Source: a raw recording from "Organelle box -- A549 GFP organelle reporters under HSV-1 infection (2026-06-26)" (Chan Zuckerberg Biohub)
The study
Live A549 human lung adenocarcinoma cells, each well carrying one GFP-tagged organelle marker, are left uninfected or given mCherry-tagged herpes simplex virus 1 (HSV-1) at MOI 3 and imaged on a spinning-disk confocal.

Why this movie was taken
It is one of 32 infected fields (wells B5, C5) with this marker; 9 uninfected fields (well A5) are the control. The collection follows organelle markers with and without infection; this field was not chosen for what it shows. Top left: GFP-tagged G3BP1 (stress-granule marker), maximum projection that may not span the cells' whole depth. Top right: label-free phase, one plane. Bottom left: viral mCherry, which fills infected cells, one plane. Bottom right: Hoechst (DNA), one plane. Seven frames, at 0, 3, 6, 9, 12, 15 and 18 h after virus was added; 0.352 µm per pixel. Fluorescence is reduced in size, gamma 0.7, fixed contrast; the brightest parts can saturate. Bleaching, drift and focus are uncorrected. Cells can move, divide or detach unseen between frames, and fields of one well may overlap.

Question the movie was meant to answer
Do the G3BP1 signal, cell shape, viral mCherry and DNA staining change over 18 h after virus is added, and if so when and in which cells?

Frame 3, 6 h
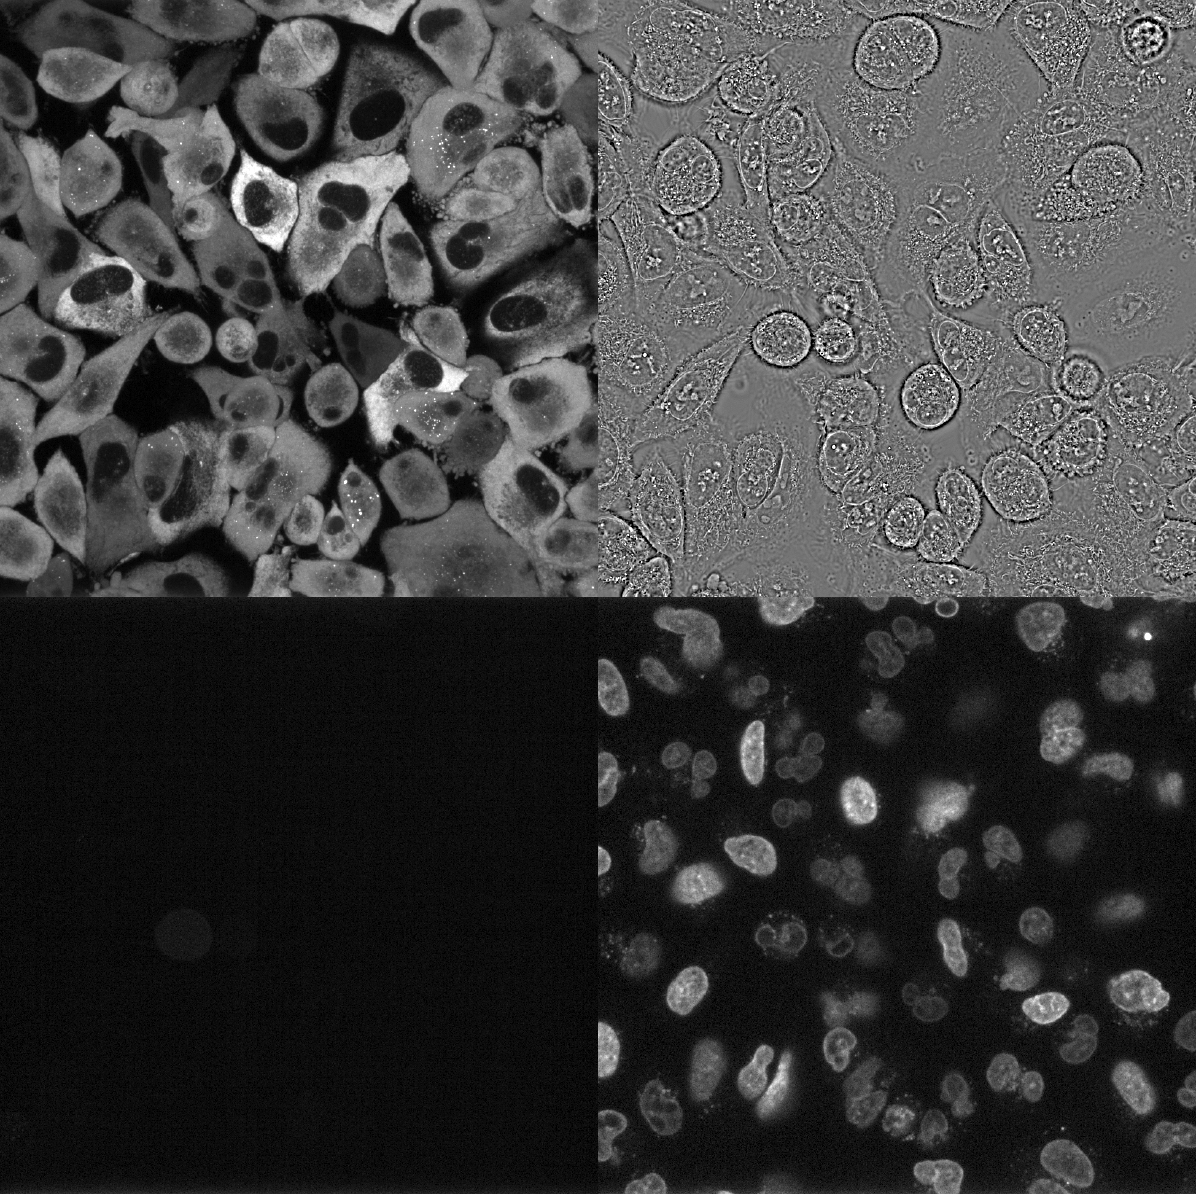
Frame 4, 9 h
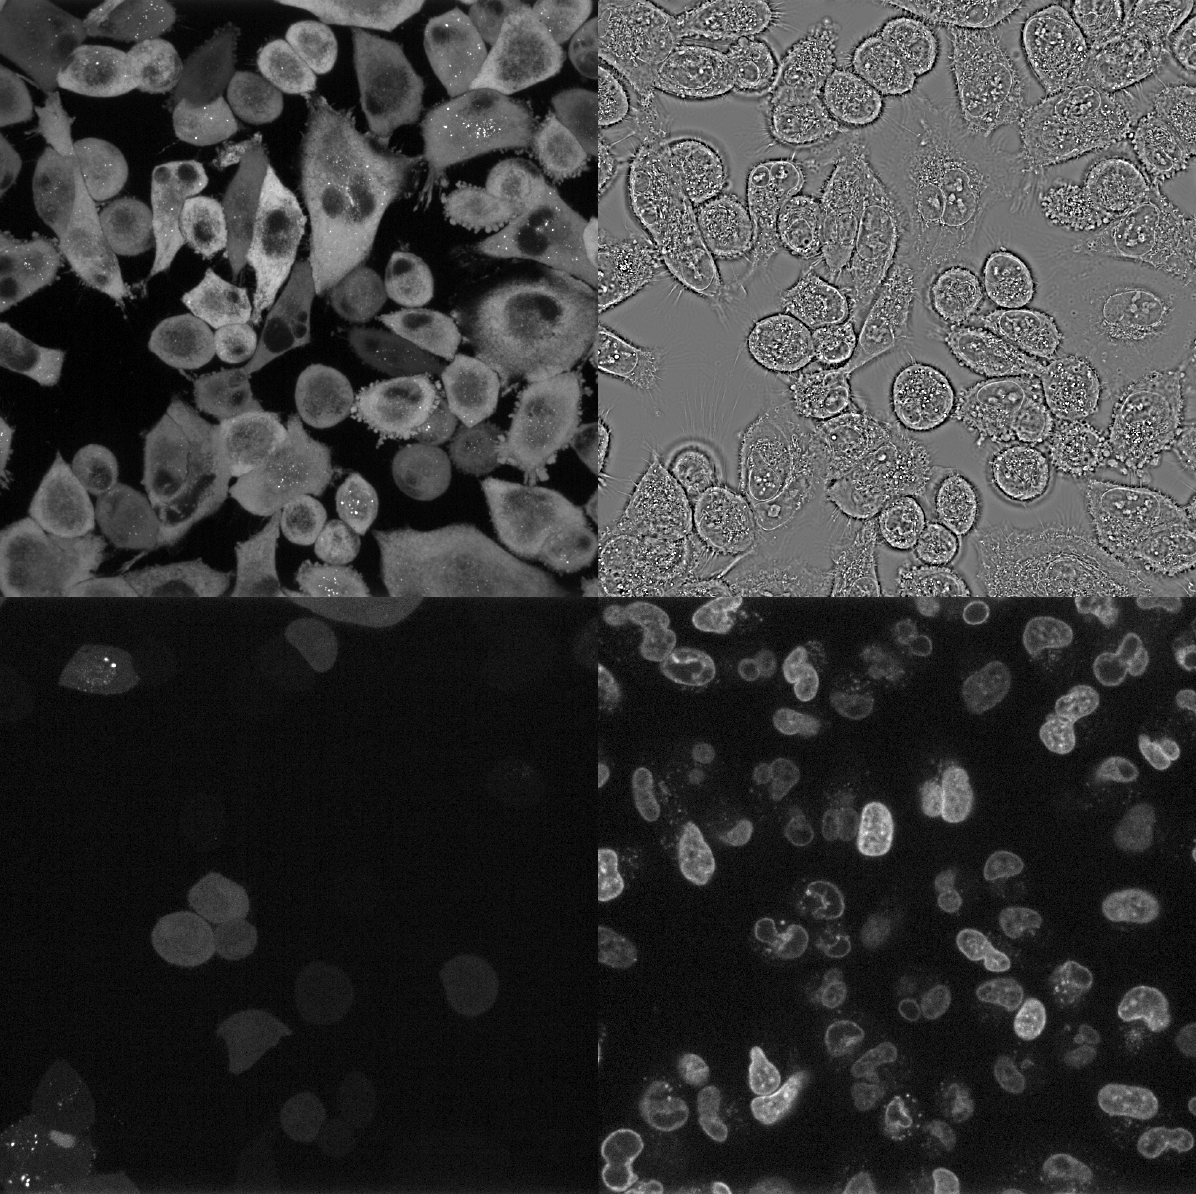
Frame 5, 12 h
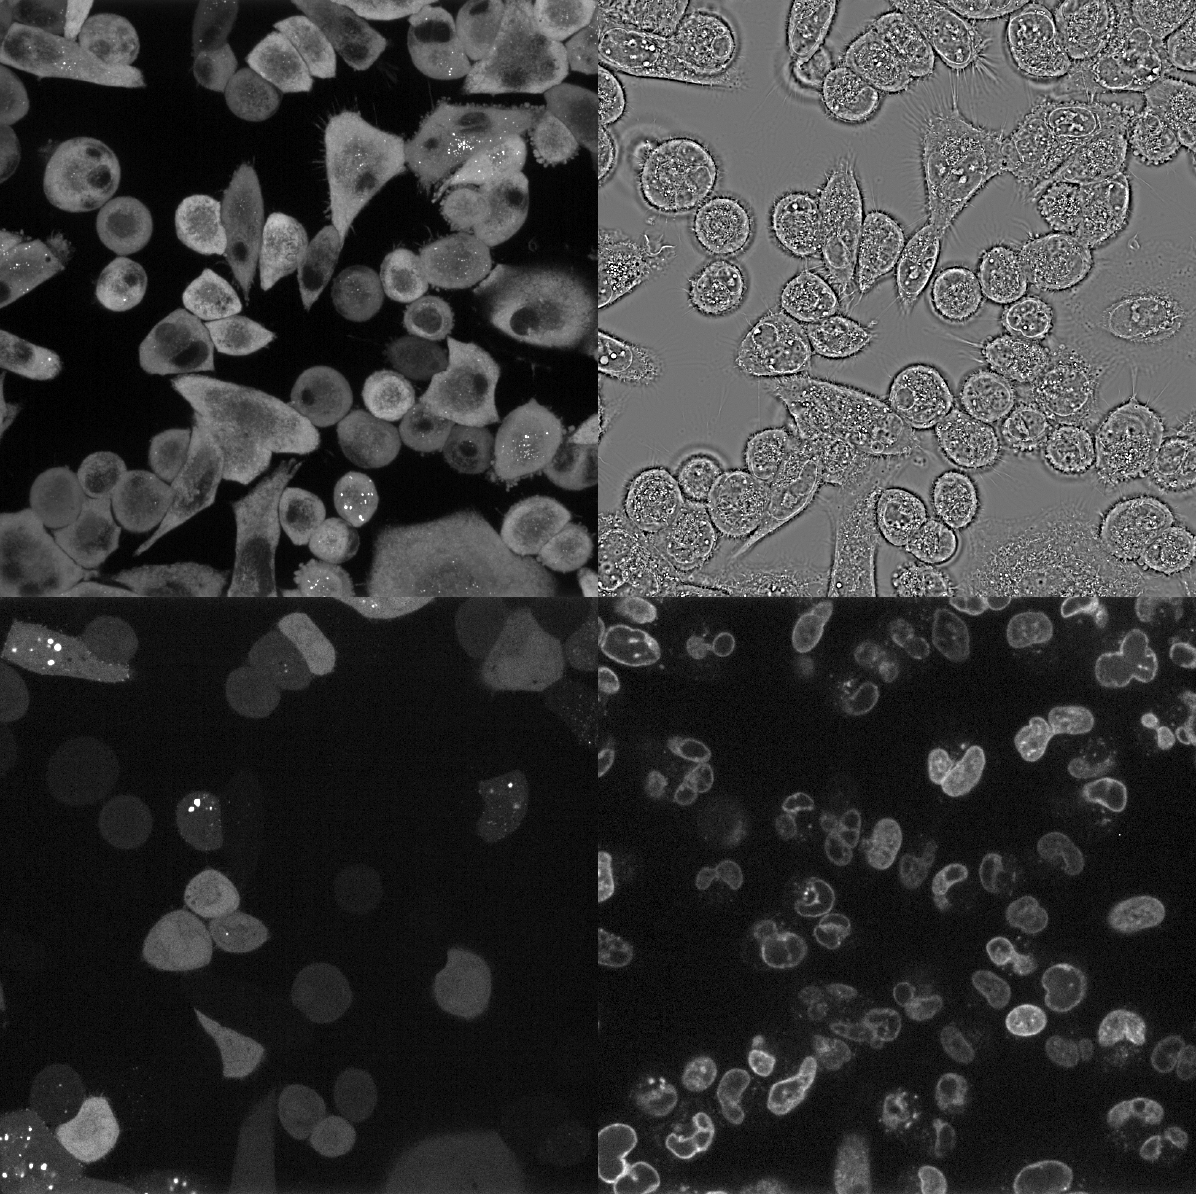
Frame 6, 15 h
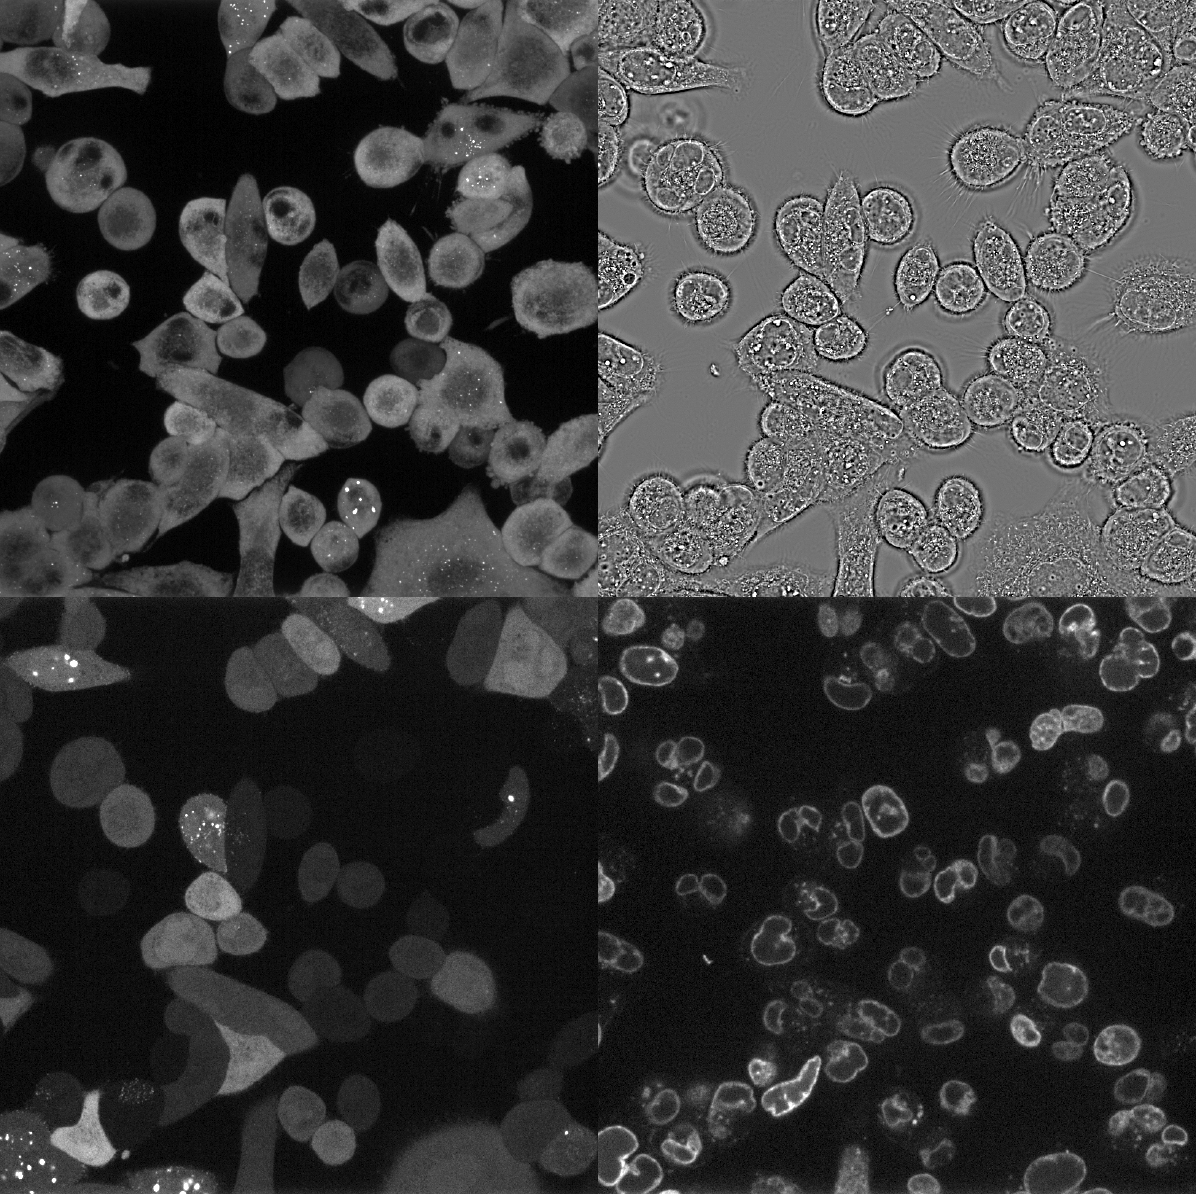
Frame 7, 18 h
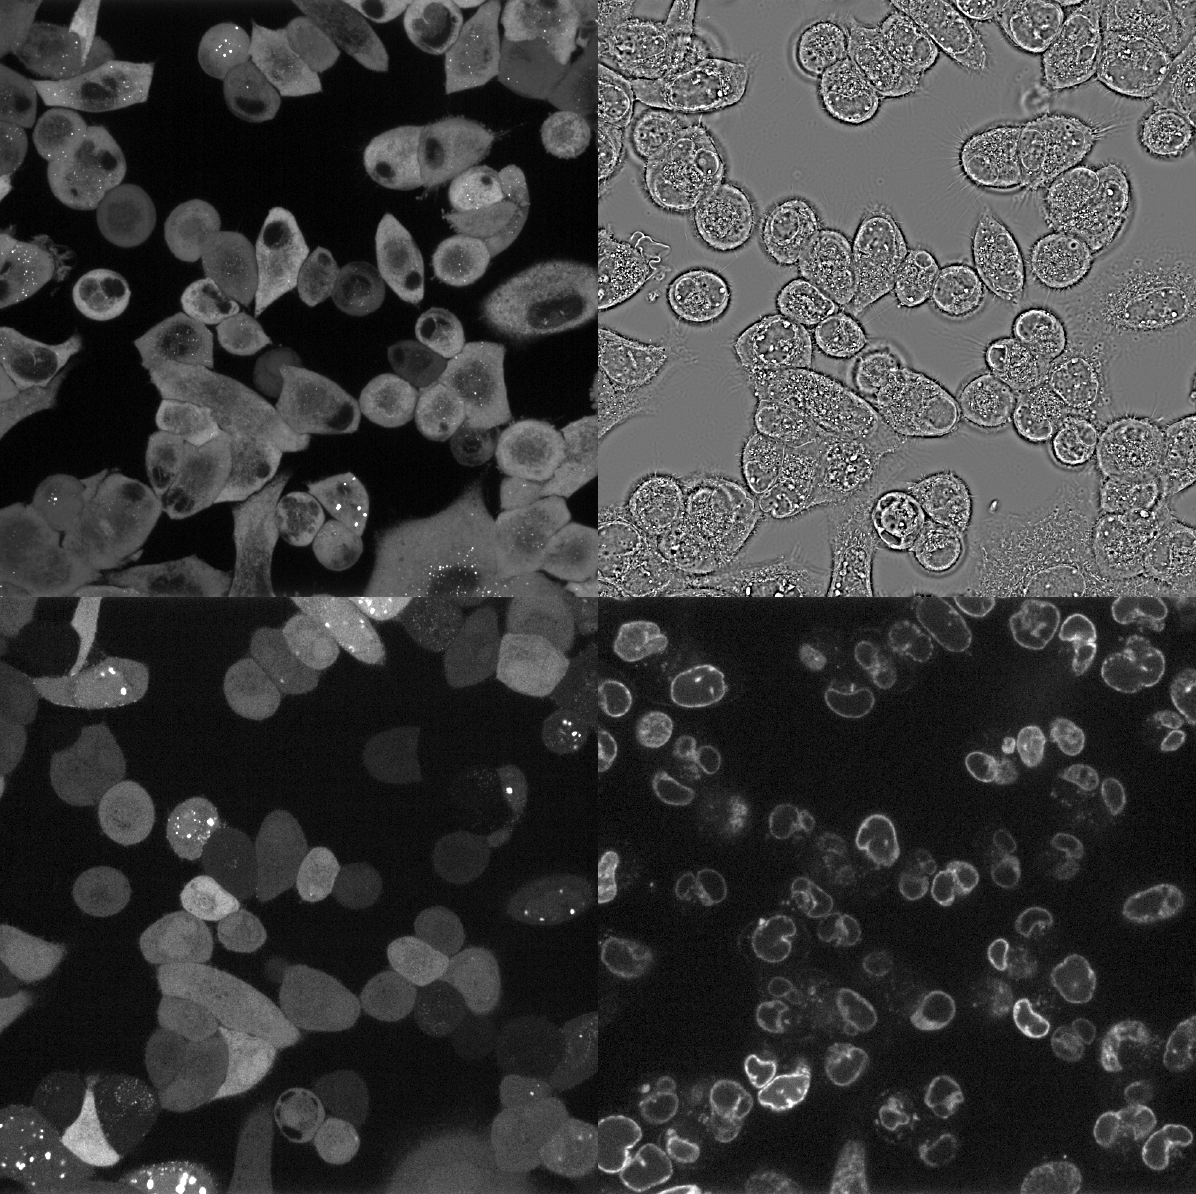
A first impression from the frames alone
A giant infected cell appears to condense G3BP1 in two episodes, the second late and perinuclear. Seen: a loose group of small foci at 6 h, few at 9-12 h, about thirty around the nucleus at 15 h, and brighter, more crowded ones at 18 h, after mCherry came on. Inference: an early response may be suppressed and then escape control late, or the late foci may be a different body, such as G3BP1 recruited to a perinuclear viral or aggregate site. This runs against a simple rule that viral expression prevents condensation. Flatness makes foci easier to see, but this cell is flat throughout, so shape alone does not explain the return.

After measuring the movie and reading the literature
Late stress-protein dots in three flat herpes-infected cells
In one very large flat cell infected with herpes simplex virus, small dots of the stress-granule protein G3BP1 are seen at 6 h, are nearly gone at 9 h, and become more numerous and brighter around the nucleus by 15-18 h; late dots also rise in both other flat infected cells that were counted, but the disappearance in between rests on this one cell and could be a projection effect.

The tests that would settle this finding could not be run: full z-stacks, a second granule marker and viral mutants. The projection evidence is partly against its central claim. Between 6 and 9 h, just when the foci disappear, the field-wide nuclear/ring GFP ratio rises from 0.44 to 0.71 and edge sharpness falls.

HSV-1 is generally thought to keep stress granules from building up; a review opened here says they do not accumulate with strains F and KOS and appear late when vhs is defective. Dots that come, go and return in one infected cell are therefore worth checking.

As images, the dots are as described. Around the giant cell's nucleus, foci number 13 at 6 h, 2 at 9 h, 8 at 12 h, 29 at 15 h and 35 at 18 h; the inverted image gives 1, 0, 0, 1 and 16, and with a stricter cut 18 h is 27 against 2. The ten strongest spots average 81, 42, 74, 127 and 218, so by brightness the trough is a single frame. mCherry is barely above background at 9 h and clear at 12 h. Foci carry no mCherry excess; a small Hoechst excess is unexplained.

The late rise is the firmer part. It occurs in 3 of 3 flat infected cells counted, from both infected wells, and not in the 1 giant uninfected cell counted. The cells were picked by eye, and the C5_10 count is partly nuclear edge and does not grow after 12 h. C5_12 looks similar but was not counted. Whole-field counts do not show a population-wide rise above texture. From 12 to 18 h the field ratio is flat and a neighbour's foci brighten modestly (341 to 432), while the main cell's spots almost triple. Its nucleus does darken, so some change in shape or depth accompanies the rise.

The two-episode claim stands by count in 1 of 3 infected cells. The C5_10 cell looks biphasic, but its early count is below its dark-peak control and its low falls in a retracted state; the B5_9 cell has no dip. In the main cell, spots halve at 9 h while the neighbour's drop 23%, which leaves real dissolution possible, about 45%.

The nature of the bodies is untested. Late stress granules are the simplest reading: the nearest paper reports GFP-G3BP1 granules in HSV-1-infected HT1080 cells at 24 and 36 h. RNase-L-type bodies or recruitment to a viral or aggregate site remain open.

Verdict: observation confirmed as an image; late foci supported in the cells counted and ordinary in kind; suppression followed by escape is not shown.

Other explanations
1. The maximum projection, or cell shape, hid foci at 9 h (about 45% for the trough; 10-15% for the late rise). For: the field-wide nuclear/ring GFP ratio rose from 0.44 at 6 h to 0.71 at 9 h and edge sharpness fell from 119 to 93; the reference neighbour's strongest foci also dipped at 9 h (344, 265, 341); the giant nucleus looks smaller in Hoechst at 9 h; the C5_10 cell was retracted at its low (area 6901 px against 11007 before and 14608 at 12 h). Also for the late rise: core/ring in the main cell fell from 0.71 at 12 h to 0.54 and 0.34, so its shape or covered depth changed. Against: the reference dip is 23% while the main cell's spots halved; main-cell core/ring barely moved from 6 to 9 h (0.64, 0.68); the field ratio was flat at 12-18 h (0.75, 0.78, 0.77) while main-cell spots rose from 74 to 218 and the reference only from 341 to 432.
2. Two different bodies, such as early stress granules and late RNase-L-type bodies or recruitment to a viral or aggregate site (about 35%). One marker cannot decide.
3. Bleaching, saturation or field-wide focus making the late rise: <5% (saturated fraction 0.0002 at 15 and 18 h).
4. Reporter overexpression combined with infection: not excluded; reporter alone is disfavoured by one control cell.

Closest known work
Nearest: PMC13431489 (opened). GFP-G3BP1 HT1080 cells with HSV-1 at MOI 1; granule-positive cells rise at 24 and 36 h; UV-inactivated virus does not do this; PERK, cGAS and STING are involved. Same: late G3BP1 puncta in HSV-1-infected reporter cells. Left as new: A549 at 15-18 h, and a possible disappearance and return within one cell, which the passages read do not report.
PMC4810271 (opened): review; granules do not accumulate with HSV-1 strains F and KOS, late ones form with vhs-defective HSV-1; G3BP-positive, TIA-1-poor granules remain in HSV-2-infected cells given pateamine A.
PMC6821131 (opened): vhs limits dsRNA and is down-regulated late; null mutants form granules.
PMC6070287 (opened): translation suppressed then restored in HSV-infected cells, very early; no G3BP1 dynamics in passages read.
PMC13426940 (opened): A549, adenovirus mutants; RNase-L bodies contain G3BP1 and are smaller and rounder than stress granules.
PMC11998503 (abstract only): pseudorabies IE180 takes G3BPs into the nucleus and blocks granules.

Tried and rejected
Whole-field focus density: bright and dark peak counts were about equal, and density per area was usually higher in mCherry-negative than in mCherry-positive area. It therefore gives no support for a population-wide late rise; the rise inside mCherry-positive area is not distinguishable from texture. A5_5 whole-field numbers were cut off in the output and not used. Automatic nuclear masks failed at the frame edge. Hand ellipses are offset by several pixels in some frames, so core/ring values are approximate. Hand polygons include nuclear edges: in C5_10 dark peaks at >0.25 are 34, 25, 35 against bright 53, 53, 50 at 12-18 h, its counts do not grow after 12 h, and its ten strongest spots fall (196, 132, 135). Inverted counts at >0.4 were not made for a check. A check failed on a shape error. Foci cannot be tracked individually at 3 h spacing. C5_12 cells and further control cells were not counted.

